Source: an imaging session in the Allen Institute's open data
# Visual cortex in a mouse that answers with its feet

This mouse was trained to lick when a picture changed, but its first answer came from its legs. It ran through most of the task and began to brake about 150 ms after a change, some 400 ms before it licked. That leaves the visual system little time. Whatever tells the animal that the picture is new has to be in the first wave of the response.

Excitatory cells about 260 µm deep carried such a signal. They responded about 1.6 times as strongly to a new picture as to a repeated one, and the difference began within 100 ms. In two areas, cells only 100 µm above them reported which picture was present but, as a group, responded no more when it was new. The mouse's mistakes help to show what the deeper signal is and where it falls short. The animal overlooked one particular picture, was fooled by missing flashes, and often noticed a change but licked too late to be paid.

## The circuit and the experiment

Primary visual cortex (V1) receives the retinal image by way of the thalamus and passes it to a ring of higher areas. Three of these were imaged together with V1: the lateromedial (LM), anterolateral (AL) and anteromedial (AM) areas. The animal was a 136-day-old male, head-fixed but free to run, whose excitatory neurons made the calcium indicator GCaMP6f. In all, 763 cells were followed at about 11 frames per second.

V1, LM and AM each had an upper field at 165–174 µm, in layer 2/3. All four areas had a deeper field at 255–275 µm. That depth is nominally near the border of layers 3 and 4, but the layer was not verified, so these cells are simply called deeper.

For an hour, one of eight natural pictures flashed for 250 ms every 750 ms, repeating until another replaced it. A lick within about 0.75 s of the change earned water, while a premature lick restarted the wait. Occasionally a flash was omitted. This was only the mouse's second session with this picture set. Five minutes of grey screen came before and after the task, and a short film ended the session.

As is usual in this cortex, responses were sparse and selective. The pictures drove 304 cells (40%), and two thirds of those responded to just one picture. Driven cells were about twice as common in the deeper fields of V1 and LM (51% and 59%) as in the noisier upper ones (21% and 29%). All measurements below come from this one session. Results from other work and guesses are marked as such.

## 1. The decision is visible long before the lick

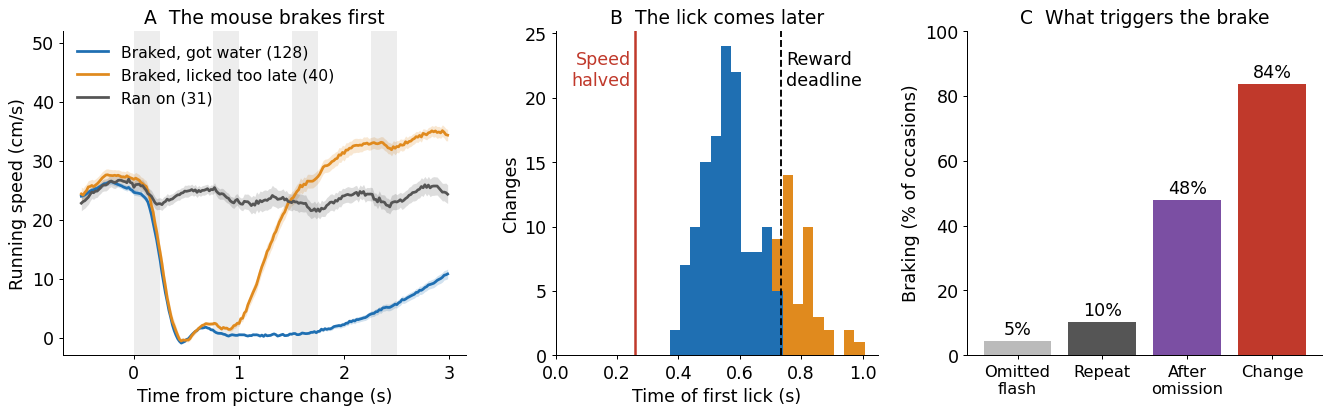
In the figures, grey bars mark the times of flashes, and shading and error bars show standard errors.

By the official score the mouse was mediocre, with 137 hits on 233 changes (59%). Its running tells a different story. It was running, at about 26 cm/s, when 202 of those changes arrived, and it braked for 169 of them (84%). Braking here means losing at least 70% of its speed in about half a second. The act was nearly all or none: speed began to fall at about 150 ms and had halved by 258 ms. A lick followed 168 of the 169 stops, and none of the 31 changes through which the mouse clearly ran on.

The lick was slow and variable. Rewarded licks came at a median of 0.55 s, but 40 others just missed the deadline, at a median of 0.79 s. On those trials the mouse braked as promptly as on hits, halving its speed by 267 ms, and the driven cells responded to the change just as strongly. So 40 of the 96 official misses were successful detections.

The likely reason is that this mouse stops before it licks, and that the variable delay arises after the visual decision. Any cortical activity later than about 150 ms may therefore be a consequence of the decision as well as a cause.

## 2. Deeper cells mark a change, while upper cells in V1 and LM mostly do not

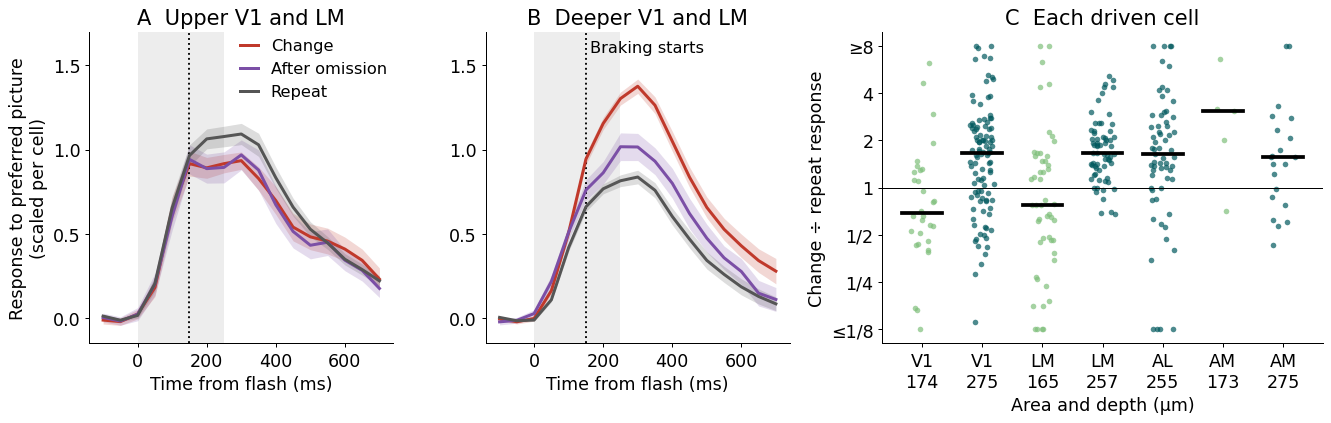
The median driven cell in deeper V1 and LM responded 1.7 times as strongly when its preferred picture was new as when it had been repeating, allowing for calcium still fading from the previous flash. The ratio was 1.6 in AL and deeper AM. In the upper fields of V1 and LM it was about 0.8, and the difference between depths was clear in each area (p < 0.001). Of 154 deeper cells in these two areas, 69 significantly favoured the new picture and 5 the repeated one. Among upper cells the two kinds were about equally common, each roughly one in seven.

The upper cells were not short of visual information. Their joint activity identified the picture on 98% of held-out flashes, against 100% for the deeper cells. They offered a fairly steady report of what was on the screen, while the deeper cells weighted that report by recent history.

Movement does not explain the contrast. It remained when changes and repeats were compared only on occasions when the mouse braked (ratios of 1.7 and 0.9). It also held in both halves of the session. But it is a matter of degree. The most strongly driven upper cells had a ratio of about 1.2, and the handful of driven cells in upper AM behaved like deeper ones. The neuropil, the mesh of axons and dendrites between cell bodies, favoured changes even in upper V1 and LM, by 1.6 to 1.9 times.

The probable mechanism is adaptation: synapses used by one picture weaken, and a new picture arrives through rested ones. Why the upper cells escape is less clear. Other work shows that layer 2/3 of V1 mixes cells that weaken with cells that strengthen during stimulation, depending on which interneurons inhibit them (Nature Communications 2022, PMC8873261). One guess is that inhibition onto the upper cells fades along with their excitation, leaving their output level.

## 3. The change signal arrives in time to trigger the brake

The neuropil of deeper V1, LM and AL began to respond 50–75 ms after a flash, and it already distinguished changes from repeats in that interval. Cell bodies did so by 75–100 ms in deeper V1 and LM, and by 100–125 ms in AL. The earliest cellular signal thus led the brake by roughly 50–75 ms, even though calcium lags spiking.

The areas did not take turns in a neat sequence. The median deeper cell reached half its peak at 142 ms in V1, 109 ms in LM, 106 ms in AL and 175 ms in AM. Differences within an area were larger than those between areas, with most cells falling between about 75 and 250 ms. Fewer than one driven cell in ten reached half its peak only after the picture had gone, but about a quarter did so in deeper AM.

These times describe calcium build-up, so they do not mean that LM fires before V1. They do suggest that the preference for change is built into the first feedforward volley, with little time for a comparison fed back from elsewhere. AM came last, and its neuropil distinguished changes only at about 100 ms. Much of its response overlaps the stop itself, which makes it a weaker candidate for starting it.

## 4. A missing flash fools the mouse more than its cells

If the mouse relies on rested synapses, a longer rest should deceive it, and it did. It braked on only 5% of omitted flashes, against 10% of ordinary repeats. But when the same picture returned after the omission, it braked 48% of the time (46 of 96). Its lower speed after the gap and the time it had waited would predict only about 20%.

The deeper cells leaned the same way, but only slightly. Relative to an ordinary repeat, their response was 1.1 after an omission and 1.6 after a true change. One skipped flash thus restored roughly a quarter of what repetition had removed, and the upper cells of V1 and LM gained nothing. Extra licking after omissions is known in this task, and a network model with depressing synapses reproduces it (PLoS Computational Biology 2021, PMC8480767). Here the recovery may contribute, but the early response was no larger on the returns that stopped the mouse than on those that did not.

Nor did the early response of the deeper cells predict which ordinary repeats would make the mouse stop: it separated stops from non-stops with a score of 0.49, where 0.5 is chance and 1 is perfect. Having already slowed down was a much better predictor (0.78). False stops also rose from 3% on the fourth to sixth repeats to 16% on the ninth to eleventh, easing to 11% thereafter. The mouse probably combines a sensory signal with an expectation of when a change is due.

## 5. One picture is represented clearly and still overlooked

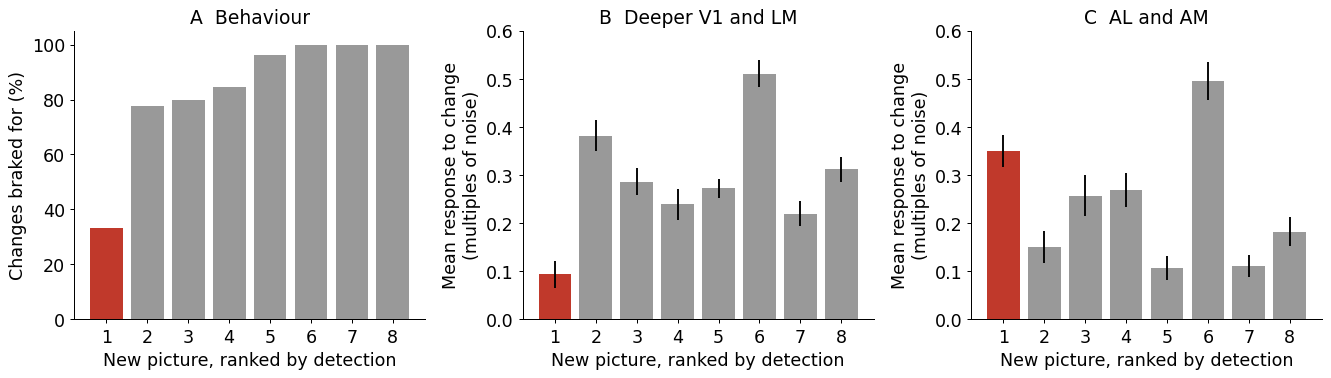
The mouse braked for only 9 of 27 changes to one picture (red), compared with 160 of 175 changes to the other seven. The difficulty ran one way, since it braked for all 28 changes away from that picture. It also made the fewest false stops while that picture repeated, 2% against 9–16%.

The cortex had not confused this picture with another. Population activity identified the new picture correctly on all 31 changes that the mouse ran through, including the 18 changes to this one. What deeper V1 and LM lacked was bulk. When new, the picture recruited 6 cells there, where each other picture recruited 18 to 31. The mean response was 29% of that to the other pictures, and no larger than the response to an average repeat. It was weak even on the nine occasions when the mouse did stop. In AL and AM, however, a few strongly driven cells made its response the second largest of the eight.

One guess is that the brake listens to a surge of activity in V1 and LM, and makes poor use of the identity information available. Such a rule would catch a step from a weak picture to a strong one and miss the reverse. One-way errors also occur in the synaptic depression model mentioned above.

The evidence rests on one picture, though. Averaged over the deeper cells of all four areas, its response was about as large as that to a picture detected 96% of the time. Among the other seven, larger responses did not mean better detection, and the deficit was milder in the neuropil than in the cells. Each field also sees only part of the screen. Whether this picture was poor in effective features or already familiar to the mouse could not be established.

## 6. Stopping to drink turns the visual response down

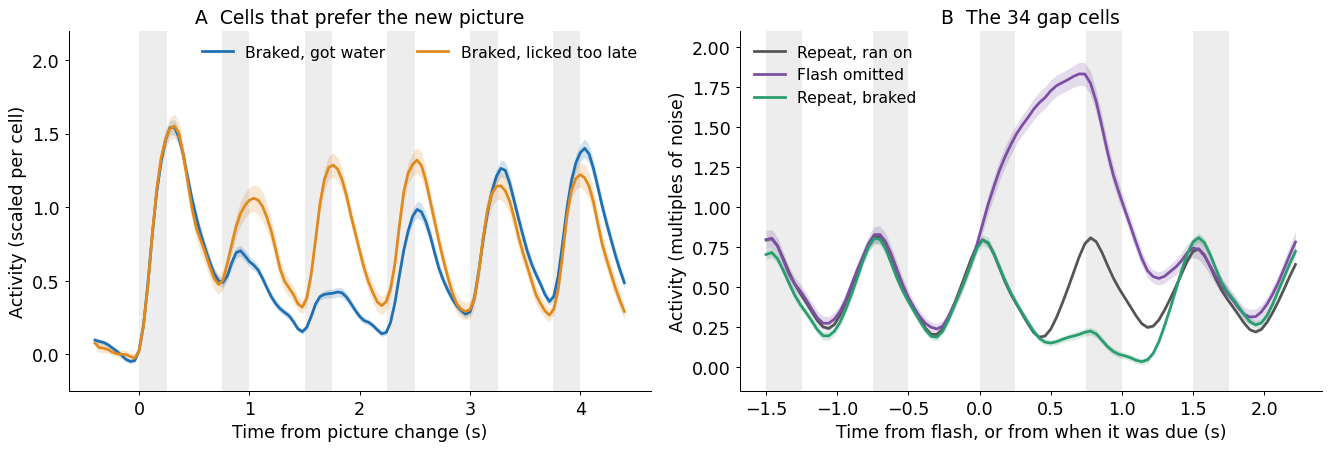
On both hits and late trials the mouse saw a change, stopped and licked, but only hits brought water (panel A). The cells responded equally to the change and then diverged. At the next flash their activity was 58% of its usual level after water and 85% without it (120 and 33 trials, p < 0.001). The unpaid mouse, however, was already setting off again. After unpaid stops of any kind that outlasted this flash, activity fell to 69%, much closer to the level after water (42 stops, p = 0.04).

One flash later, the drinking mouse's cells gave only 29% of their usual response, while in the unpaid mouse, now running, they were back to normal. At this deepest point the response was 21% of normal in V1, 28% in LM and 34% in AL; the few driven cells in AM varied too much to rank. It largely recovered by the following flash, about 1.7 s after the water.

The dip is not further adaptation, because responses stayed at 83–89% over the same flashes when the mouse ran through a change. The eye remained open, and the pupil narrowed by only about 3%. The brain shifted slightly at each stop, but larger shifts did not bring deeper dips. Stopping probably accounts for much of the effect: during quiet standing late in the session, responses were 44% of those during running. Water, or the faster licking that it brings, may add more.

Electrical recordings in this task have also found mainly suppression around reward, most often in V1 (Frontiers in Behavioral Neuroscience 2026, PMC13752079). A plausible mechanism is the loss of the gain that running is known to give visual cortex, together with inhibition linked to consumption. The code was dimmed but survived, as the whole population still identified the picture on more than 90% of flashes at the bottom of the dip.

## 7. A few cells fill the gaps between pictures

Thirty-four cells (4.5%) were active when the others were quiet (panel B above). As a group they climbed during each grey interval and were cut down by the next flash. When a flash was omitted they kept climbing, to more than twice their usual peak, until a picture returned. They made up 11% of the cells in deeper LM and AL (23 of 215) but only 1% in V1 (3 of 294). Just three of them were also driven by a picture. The rise appeared in the raw fluorescence of all 34, so it does not come from correcting for neuropil.

These cells do not seem to announce a surprise, because their climb began before the flash was due and simply continued. Nor do they merely prefer grey. Their activity late in an omission was about three times that during minutes of steady grey screen, with the mouse running in both cases. For 13 of them, its size depended on the preceding picture.

The climb also depended on behaviour. When the mouse braked for a repeat, activity in the following gap fell to a third of normal, although the screen showed exactly the same thing.

Similar ramps are known in VIP interneurons, and were reported to be rare in excitatory cells (eLife 2020, PMC7043888). VIP cells are excited by running and release excitatory cells from inhibition. One guess is that the gap cells ride on that release, together with a rebound from the inhibition that each flash delivers. But VIP cells ramped mainly with familiar pictures, whereas this set was nearly new, and no interneurons were recorded here.

## 8. The picture ensembles show no sign of reassembling on a blank screen

Cells driven by the pictures were mostly quiet without them. During running, they produced on average 3.6 large calcium transients per minute in the task and 0.8 on the grey screen. The remaining cells changed much less, from 1.5 to between 1.0 and 1.2. Spontaneous activity therefore came mostly from cells that the task pictures did not drive. Many of those were visual nonetheless: 49% responded reliably to the film, much like the 52% of picture-driven cells.

Cells sharing a preferred picture, and so driven together, had a mean correlation of 0.12 during the task, against zero for other pairs. On the grey screen that advantage vanished. The correlations were 0.009 and 0.008 before the task, and 0.010 for both kinds of pair after it. An hour of rewarded viewing left no detectable tendency for these groups to fire together by themselves.

The simplest reading is that shared visual input holds the groups together, more than strong connections among their members. The test is limited, however. The cells were sparsely active, the mouse was awake and mostly running, and rare replay could have been missed.

## What the session suggests

In this mouse, visual cortex held a nearly perfect description of the current picture, yet behaviour followed something cruder. On average, braking went with the size of an early, adapting response in deeper V1 and LM, though that response predicted single decisions only weakly. Expectation seems to have supplied further stops, and stopping to drink then reshaped what the cortex did next. These are correlations from one animal on one day, with a single field at each area and depth. They make the deeper cells of V1 and LM candidates for triggering the brake, but a parallel route, for instance through the superior colliculus, could carry a similar signal.

